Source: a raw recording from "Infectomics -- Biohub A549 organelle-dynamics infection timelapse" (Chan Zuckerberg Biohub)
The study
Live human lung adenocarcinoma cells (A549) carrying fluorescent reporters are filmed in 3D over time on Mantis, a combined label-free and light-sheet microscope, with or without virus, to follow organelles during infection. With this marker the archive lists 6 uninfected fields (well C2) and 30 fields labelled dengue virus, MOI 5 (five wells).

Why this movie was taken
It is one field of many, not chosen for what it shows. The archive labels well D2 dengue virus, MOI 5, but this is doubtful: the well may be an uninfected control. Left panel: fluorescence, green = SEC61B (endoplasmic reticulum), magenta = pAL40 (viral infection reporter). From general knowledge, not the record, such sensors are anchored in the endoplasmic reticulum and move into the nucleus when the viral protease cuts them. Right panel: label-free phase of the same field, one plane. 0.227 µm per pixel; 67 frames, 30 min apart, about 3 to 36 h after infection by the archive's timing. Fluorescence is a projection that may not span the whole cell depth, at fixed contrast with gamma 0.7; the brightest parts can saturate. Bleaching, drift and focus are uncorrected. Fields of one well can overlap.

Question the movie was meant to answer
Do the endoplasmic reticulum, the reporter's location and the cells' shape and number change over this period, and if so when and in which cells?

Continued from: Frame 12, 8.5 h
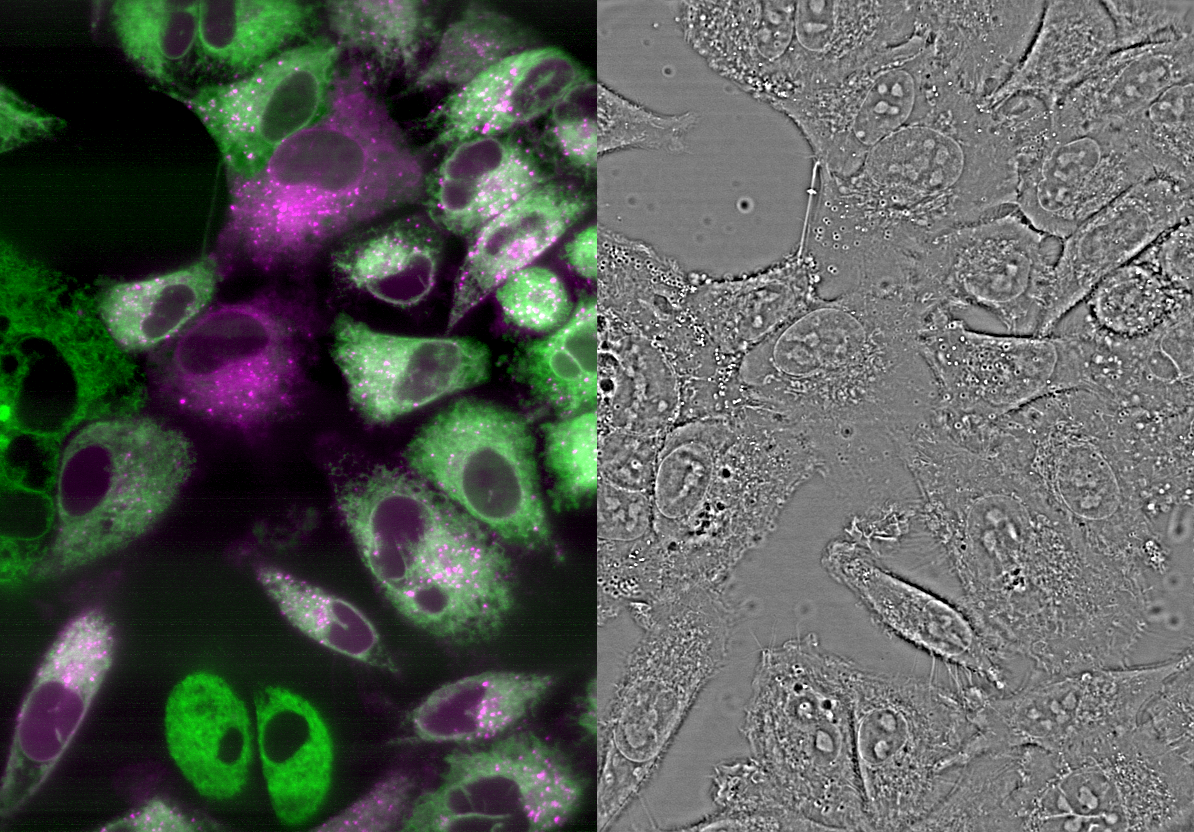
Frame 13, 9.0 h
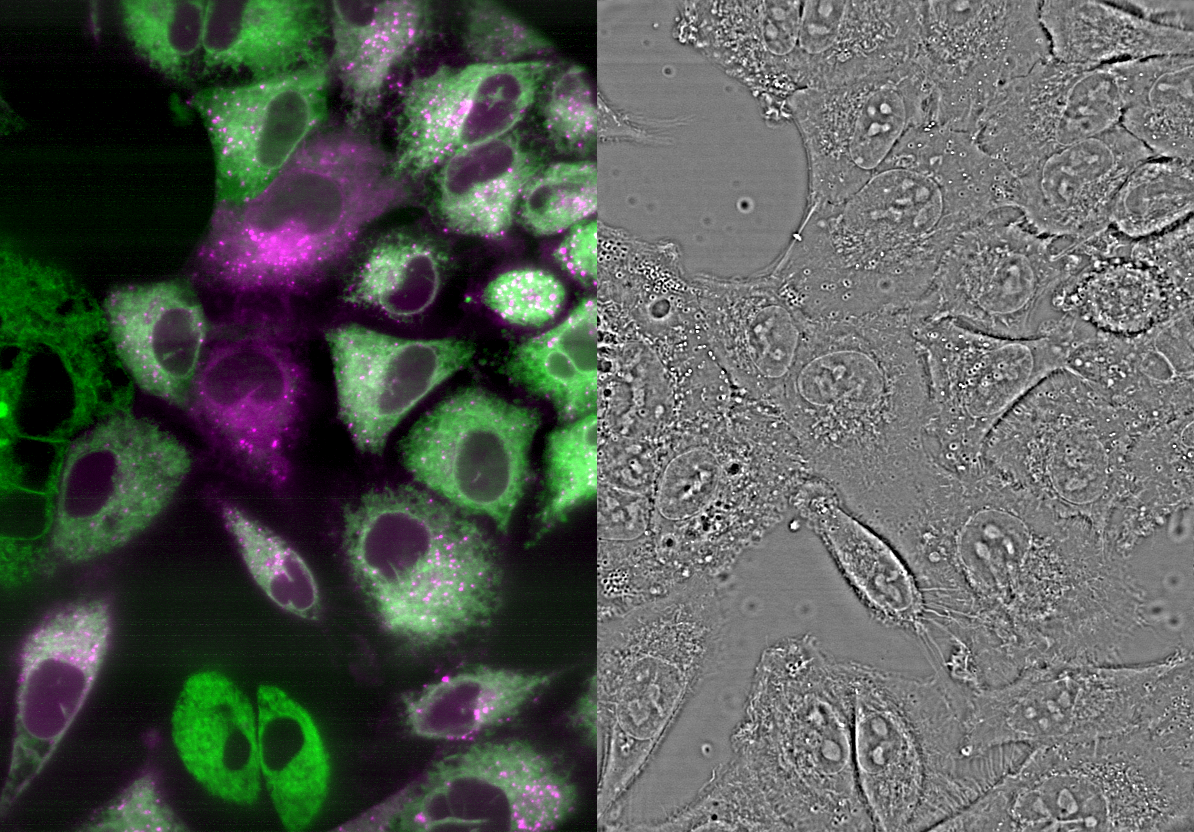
The cells keep migrating and reshaping, still with no detectable protease response. The spindle-shaped daughter travels up into contact with the neighbours ahead, its nucleus at the rear and retraction fibres stretched behind it, so its polarity has lasted. At the upper gap, the daughter with the taut thread broadens. The upper mainly pAL40 cell pushes a smooth lamella leftward, so the thread, still unbroken and carrying its bead, now lies close to its edge. The ruffled cell across the gap withdraws, leaving fibres.

In the right-hand cluster, the tailed cell pulls in its tail and becomes oval with a visible nucleus. The compact cell below it goes from round to oval, still with no clear nucleus and with many pAL40 puncta. Mitosis is possible, but so is stress or poor attachment; two daughters would decide it.

The lower mainly pAL40 cell's nucleus rounds up, crossed by a fine reporter line, probably a nuclear-envelope fold. Clear nuclei remain pAL40-poor.

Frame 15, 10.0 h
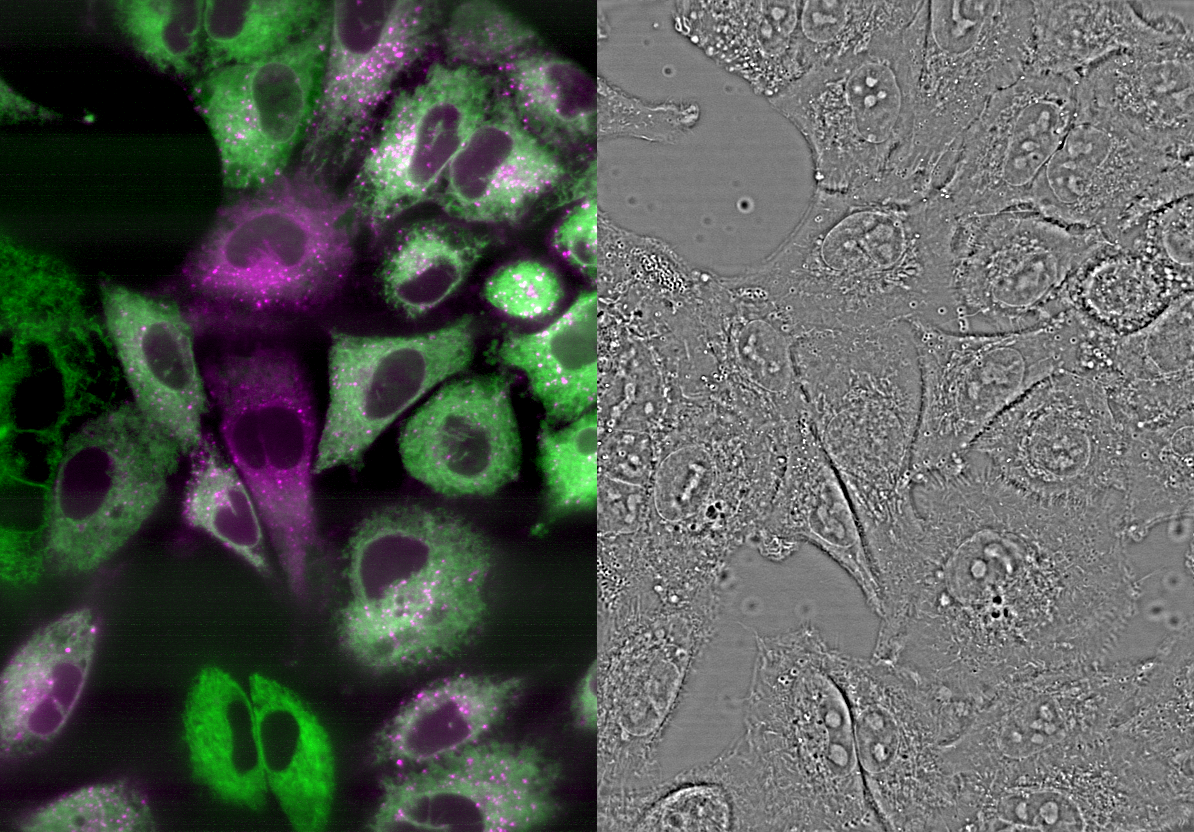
The cells are mainly migrating and changing how they press on one another, still with no detectable protease response. The lower mainly pAL40 cell elongates into a tapered tail as its nucleus shifts toward that end. The reporter line across the nucleus deepens until it looks two-lobed, supporting an envelope fold, probably from cytoskeletal squeezing. The spindle-shaped daughter flattens against this cell, halting its free migration.

The upper mainly pAL40 cell keeps moving leftward; its dense reporter mass loosens, while its indented nucleus stays reporter-poor. The beaded thread at its edge, intact at 9.5 h, is gone by 10.0 h, leaving a bright bead against the upper SEC61B neighbour; this fits the breaking of a late intercellular bridge, its midbody kept by one daughter, though a snapped retraction fibre could look alike. Across the gap, the withdrawn cell sends out a slender, bulb-tipped process containing SEC61B.

The compact punctate cell has become rounder without dividing. Other cells here completed division far faster, so ordinary mitosis is now less likely than stress, poor attachment or mitotic arrest. Below it, a flat cell rounds its outline and SEC61B lines cross its nucleus; folding or early mitosis could explain this.

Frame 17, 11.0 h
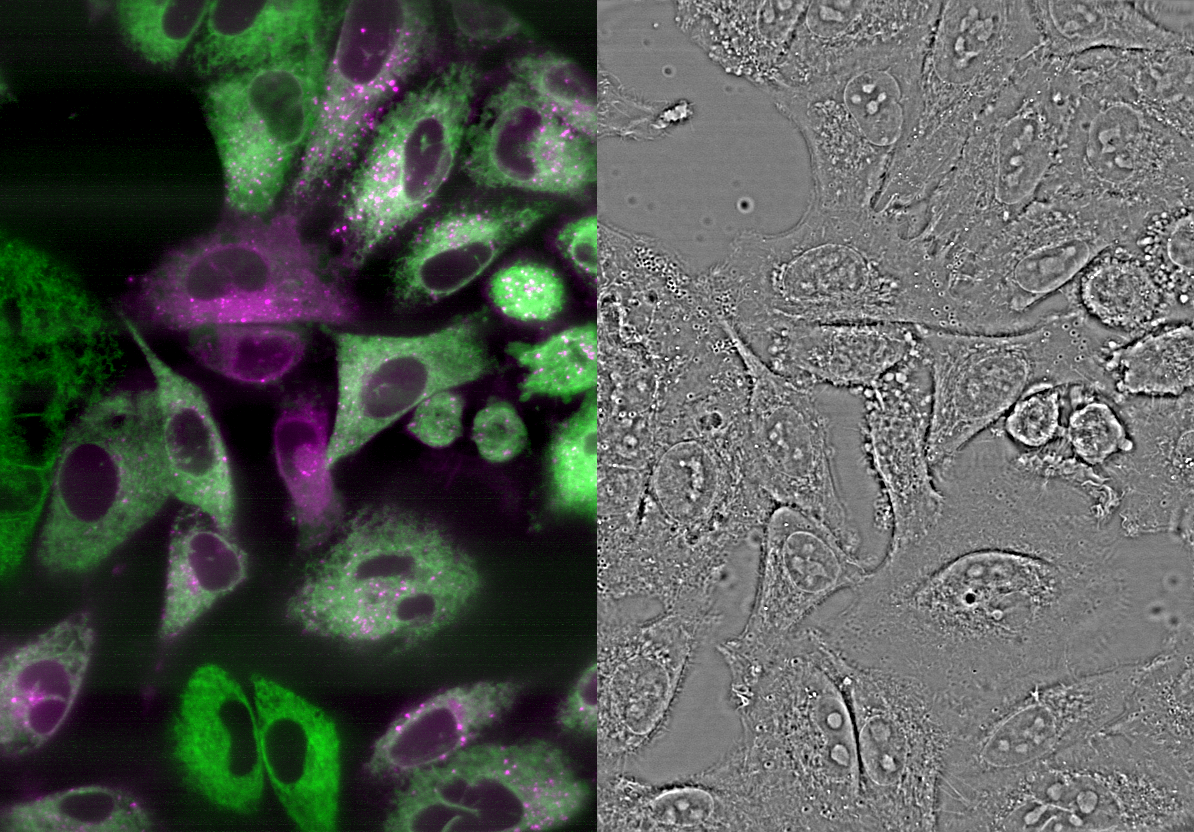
Two more cells divide, and their reporter behaviour still gives no sign of protease. The lower mainly pAL40 cell is flat at 10.0 h, round by 10.5 h with retraction fibres around it and pAL40 kept off its centre, and replaced by 11.0 h by two daughters. One lies beneath the upper mainly pAL40 cell and the other re-spreads below. Both already have pAL40-poor nuclei; the lower one's bright patch beside its nucleus is probably packed ER or Golgi.

The SEC61B cell with lines across its nucleus shows ER breaking into an irregular clear centre at 10.5 h, then two small round cells by 11.0 h, so early mitosis was the right reading. The line I blamed on squeezing in the pAL40 cell may likewise have been a prophase envelope fold, though such lines also cross nuclei that have not divided.

The compact punctate cell stays round and undivided, favouring stress or arrest. At the right edge, another cell rounds, then appears spiky and contracted without a clear nucleus, perhaps mitotic or retracting.

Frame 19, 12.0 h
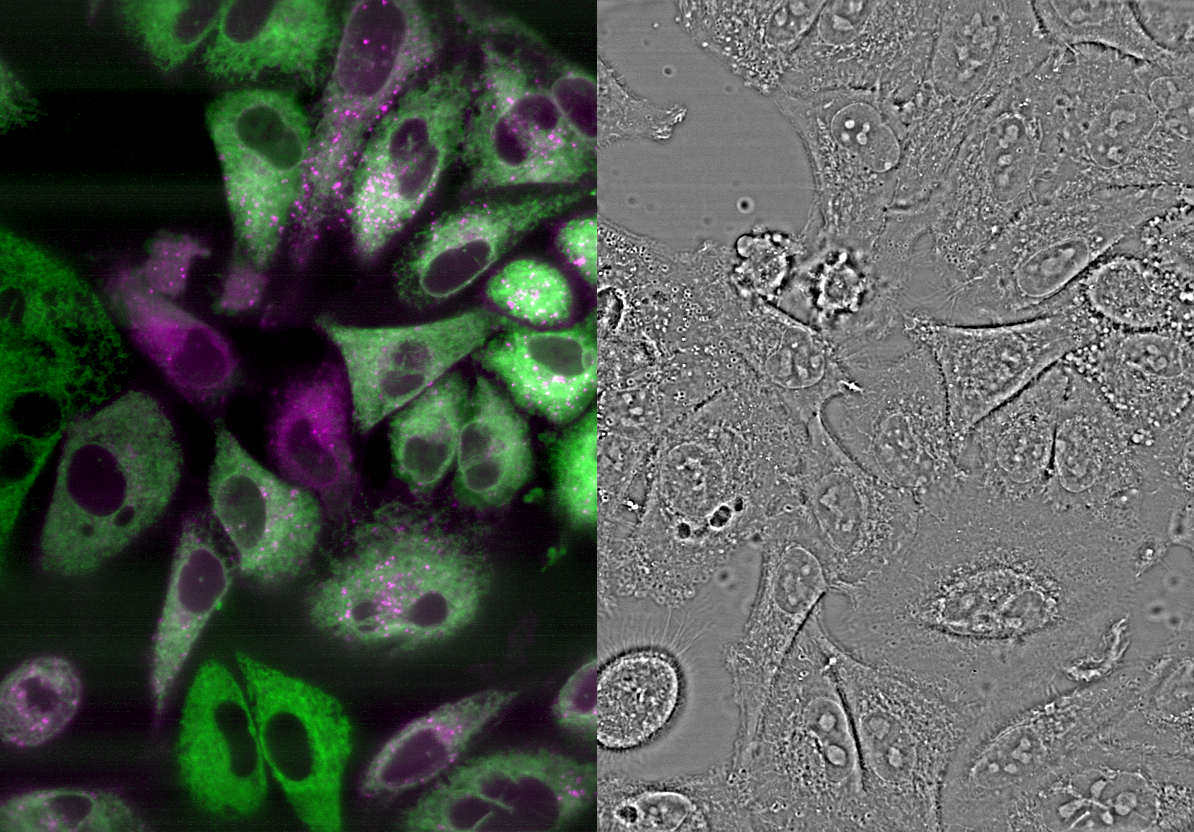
Another cell divides and a further one enters mitosis, still with no detectable protease response. In the upper mainly pAL40 cell, the clear nucleus breaks into irregular pAL40-poor patches by 11.5 h, probably as the envelope comes apart around condensing chromosomes. By 12.0 h two small blebbing bodies carrying pAL40 replace it, probably daughters in or just after cytokinesis; apoptotic fragments could look similar, so re-spreading should decide. At the lower left, a cell whose nucleus was crossed by reporter lines has rounded, with radiating retraction fibres, probably for mitosis.

The recent daughters re-spread. The SEC61B pair flattens side by side with lobed nuclei, while the mainly pAL40 daughters broaden with reporter-poor nuclei. The spiky right-edge cell regains a clear nucleus and spreads, so its contraction was transient. The compact punctate cell remains undivided.

Vacuoles excluding both markers enlarge beside one left-hand nucleus, perhaps macropinosomes. Other clear nuclei remain pAL40-poor; infection is unresolved.

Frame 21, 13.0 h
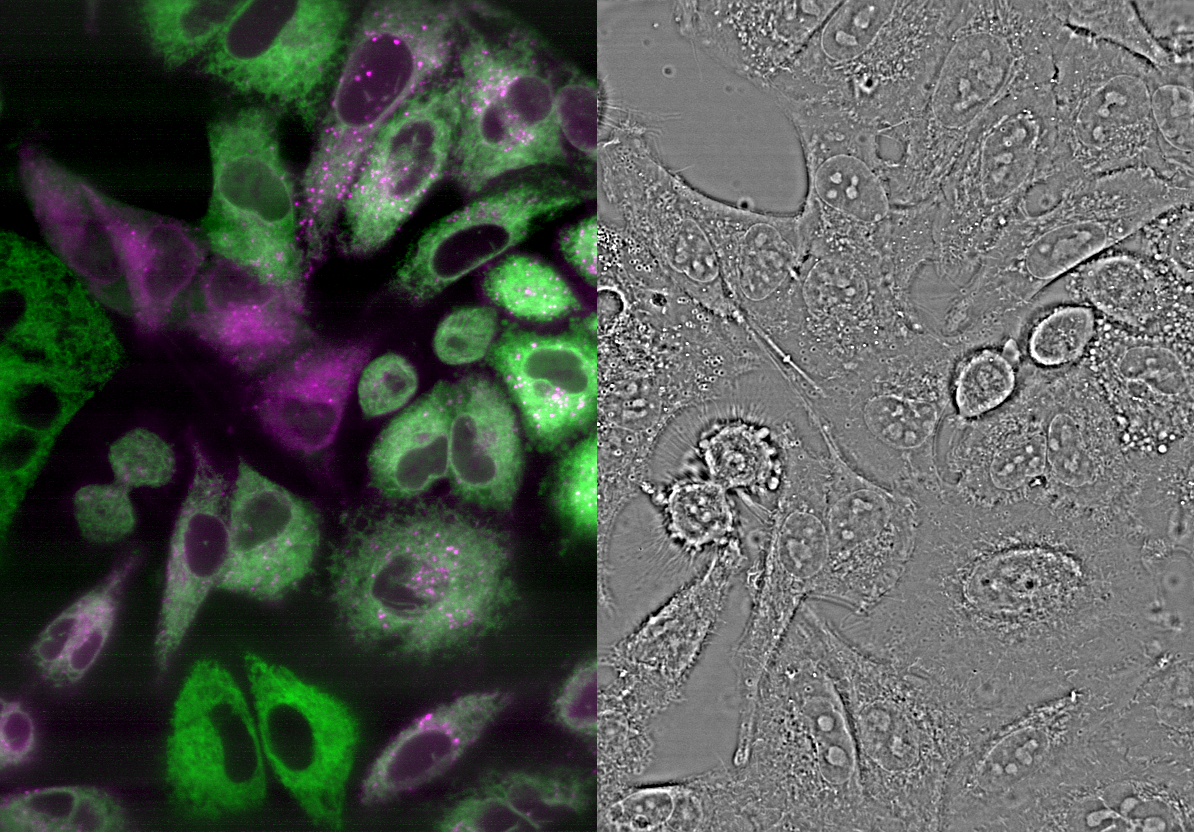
Proliferation dominates: four divisions finish or progress, with no detectable protease response. The two blebbing pAL40 bodies have re-spread by 12.5 h into daughters with clear, reporter-poor nuclei, which rules out apoptotic fragments. The round lower-left cell gave two daughters by 12.5 h, and one is now a spindle.

To the right, the triangular SEC61B/pAL40 cell whose nucleus was crossed by lines retracts by 12.5 h. Its ER opens into irregular clear patches, probably around condensed chromosomes, and two compact cells replace it by 13.0 h. This again links some such lines to approaching mitosis. The large left-hand vacuolated cell loses its dark nucleus by 12.5 h, then becomes two touching, blebbing bodies with retraction fibres, probably in cytokinesis. If so, its vacuoles did not block division.

Both markers spread evenly through those last two bodies, so reporter location there is uninformative. Clear interphase nuclei elsewhere stay pAL40-poor, and the compact punctate cell remains undivided. Continued cycling does not exclude infection.

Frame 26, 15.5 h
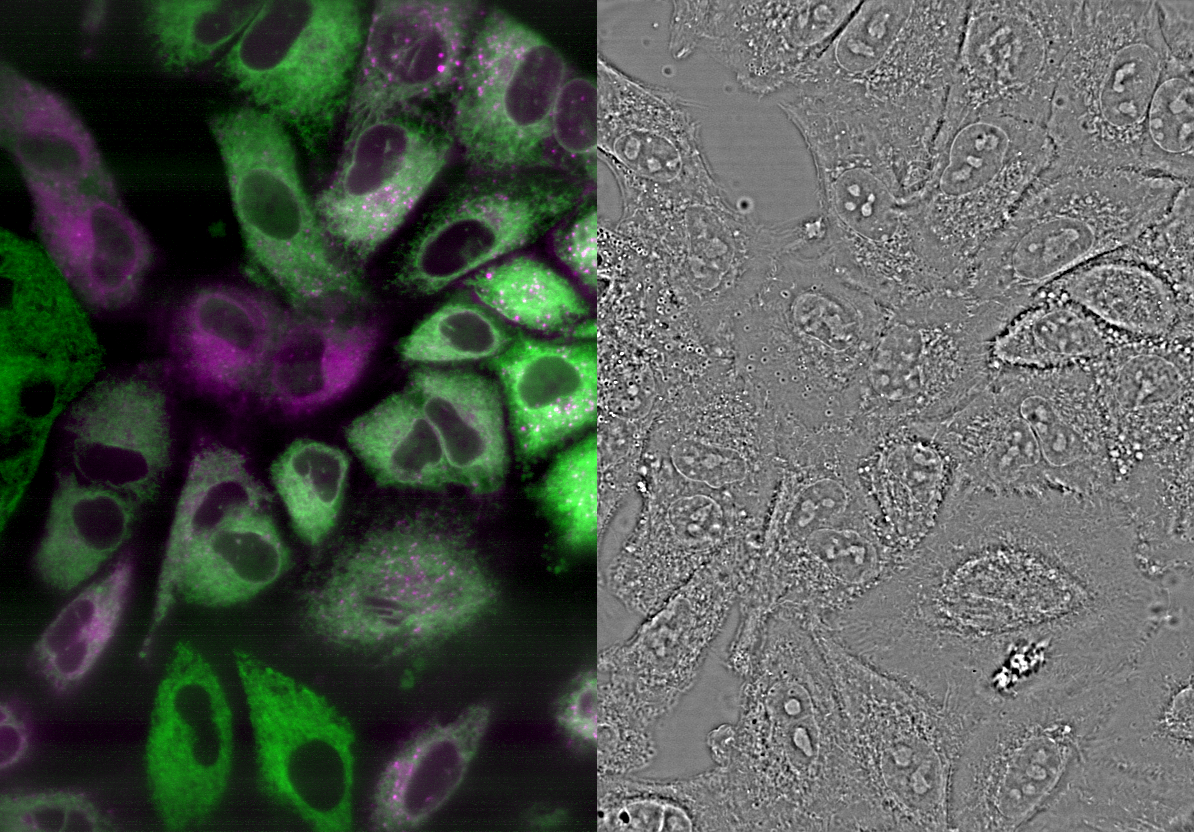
After the burst of divisions, the cells mainly re-spread and sort out their positions, with no clear new division and no detectable protease response. The two blebbing bodies flatten by 13.5 h into daughters with clear, pAL40-poor nuclei, confirming cytokinesis. The right-hand SEC61B/pAL40 pair also rebuilds interphase nuclei by 13.5 h, but the sisters part. One elongates and stays against the cluster, while the other contracts at 14.5 h, trailing a frayed edge, then re-spreads as it moves toward the lower-left neighbours. This brief retraction fits a failed adhesion during migration better than injury.

The four mainly pAL40 cells separate into two pairs: one moves up and left, while the other draws together, its dense reporter still beside the nuclei.

The compact punctate cell becomes longer and tapered without dividing, making mitotic arrest less likely. In the large flat cell below the cluster, lines increasingly cross and obscure the nucleus, from nuclear folding, approaching mitosis or a focus change. Its loss of nuclear contrast therefore cannot count as reporter cleavage.

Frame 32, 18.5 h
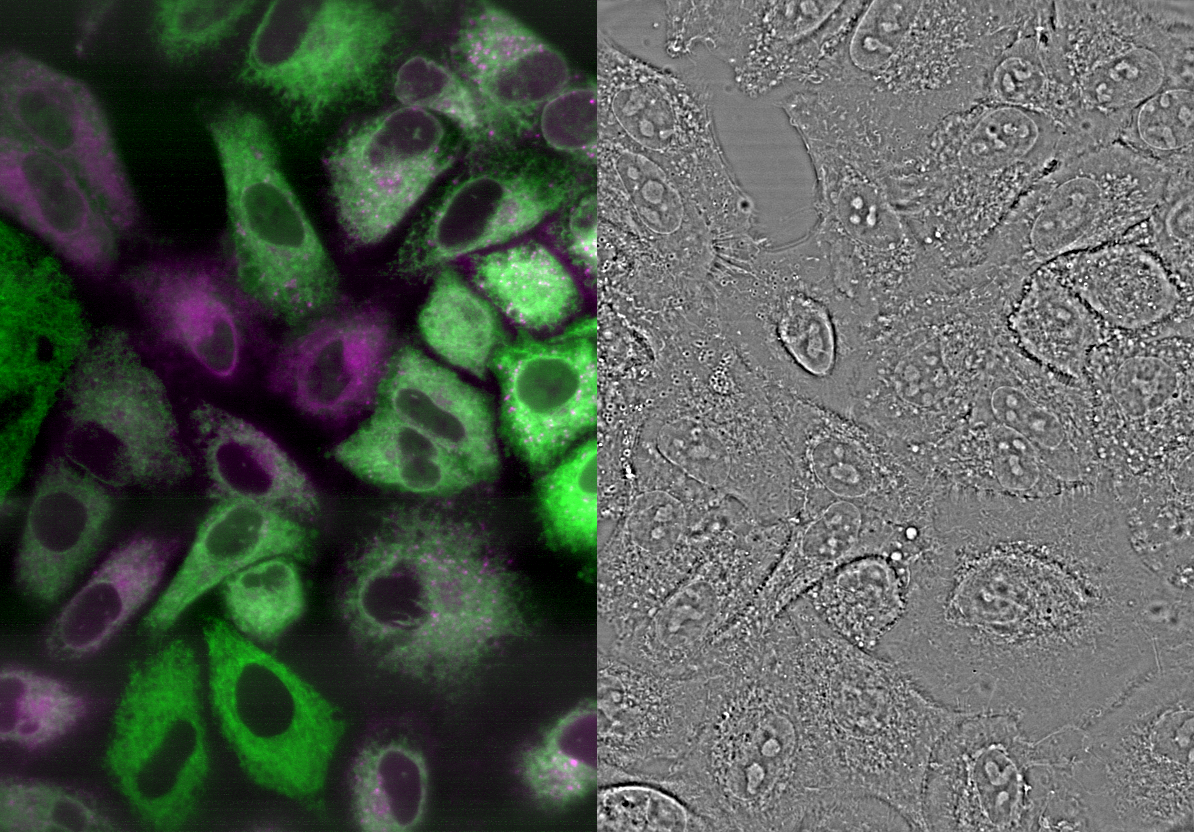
The cells keep migrating and exchanging neighbours while one divides, and reporter cleavage remains undetected. In the large flat cell below the cluster, a pAL40-poor nucleus re-emerges by 17.5 h, with the lines now gathered at one edge. This favours folding, with ER or cytoplasm overlying the nucleus, over approaching mitosis, and confirms that its lost contrast was not cleavage.

To its left, two overlapping cells part by 16.5 h. The SEC61B-richer one meets a neighbour that stretches into a spindle, then contracts by 18.5 h into a compact cell with a visible nucleus, probably by losing adhesion.

At the top, the punctate pAL40 cell, whose nucleus lines crossed at 15.5 h, rounds by 16.5 h around a marker-poor centre, probably condensed chromosomes. By 17.0 h two small bodies replace it: one re-spreads in view around a clear, pAL40-poor nucleus, and the other, at the field edge, passes out of view.

The central mainly pAL40 pair separates; the left cell's nucleus narrows and gains a sharp phase edge, perhaps from squeezing or stress. The compact punctate cell remains undivided, and its neighbour rounds too, its nucleus only intermittently visible.

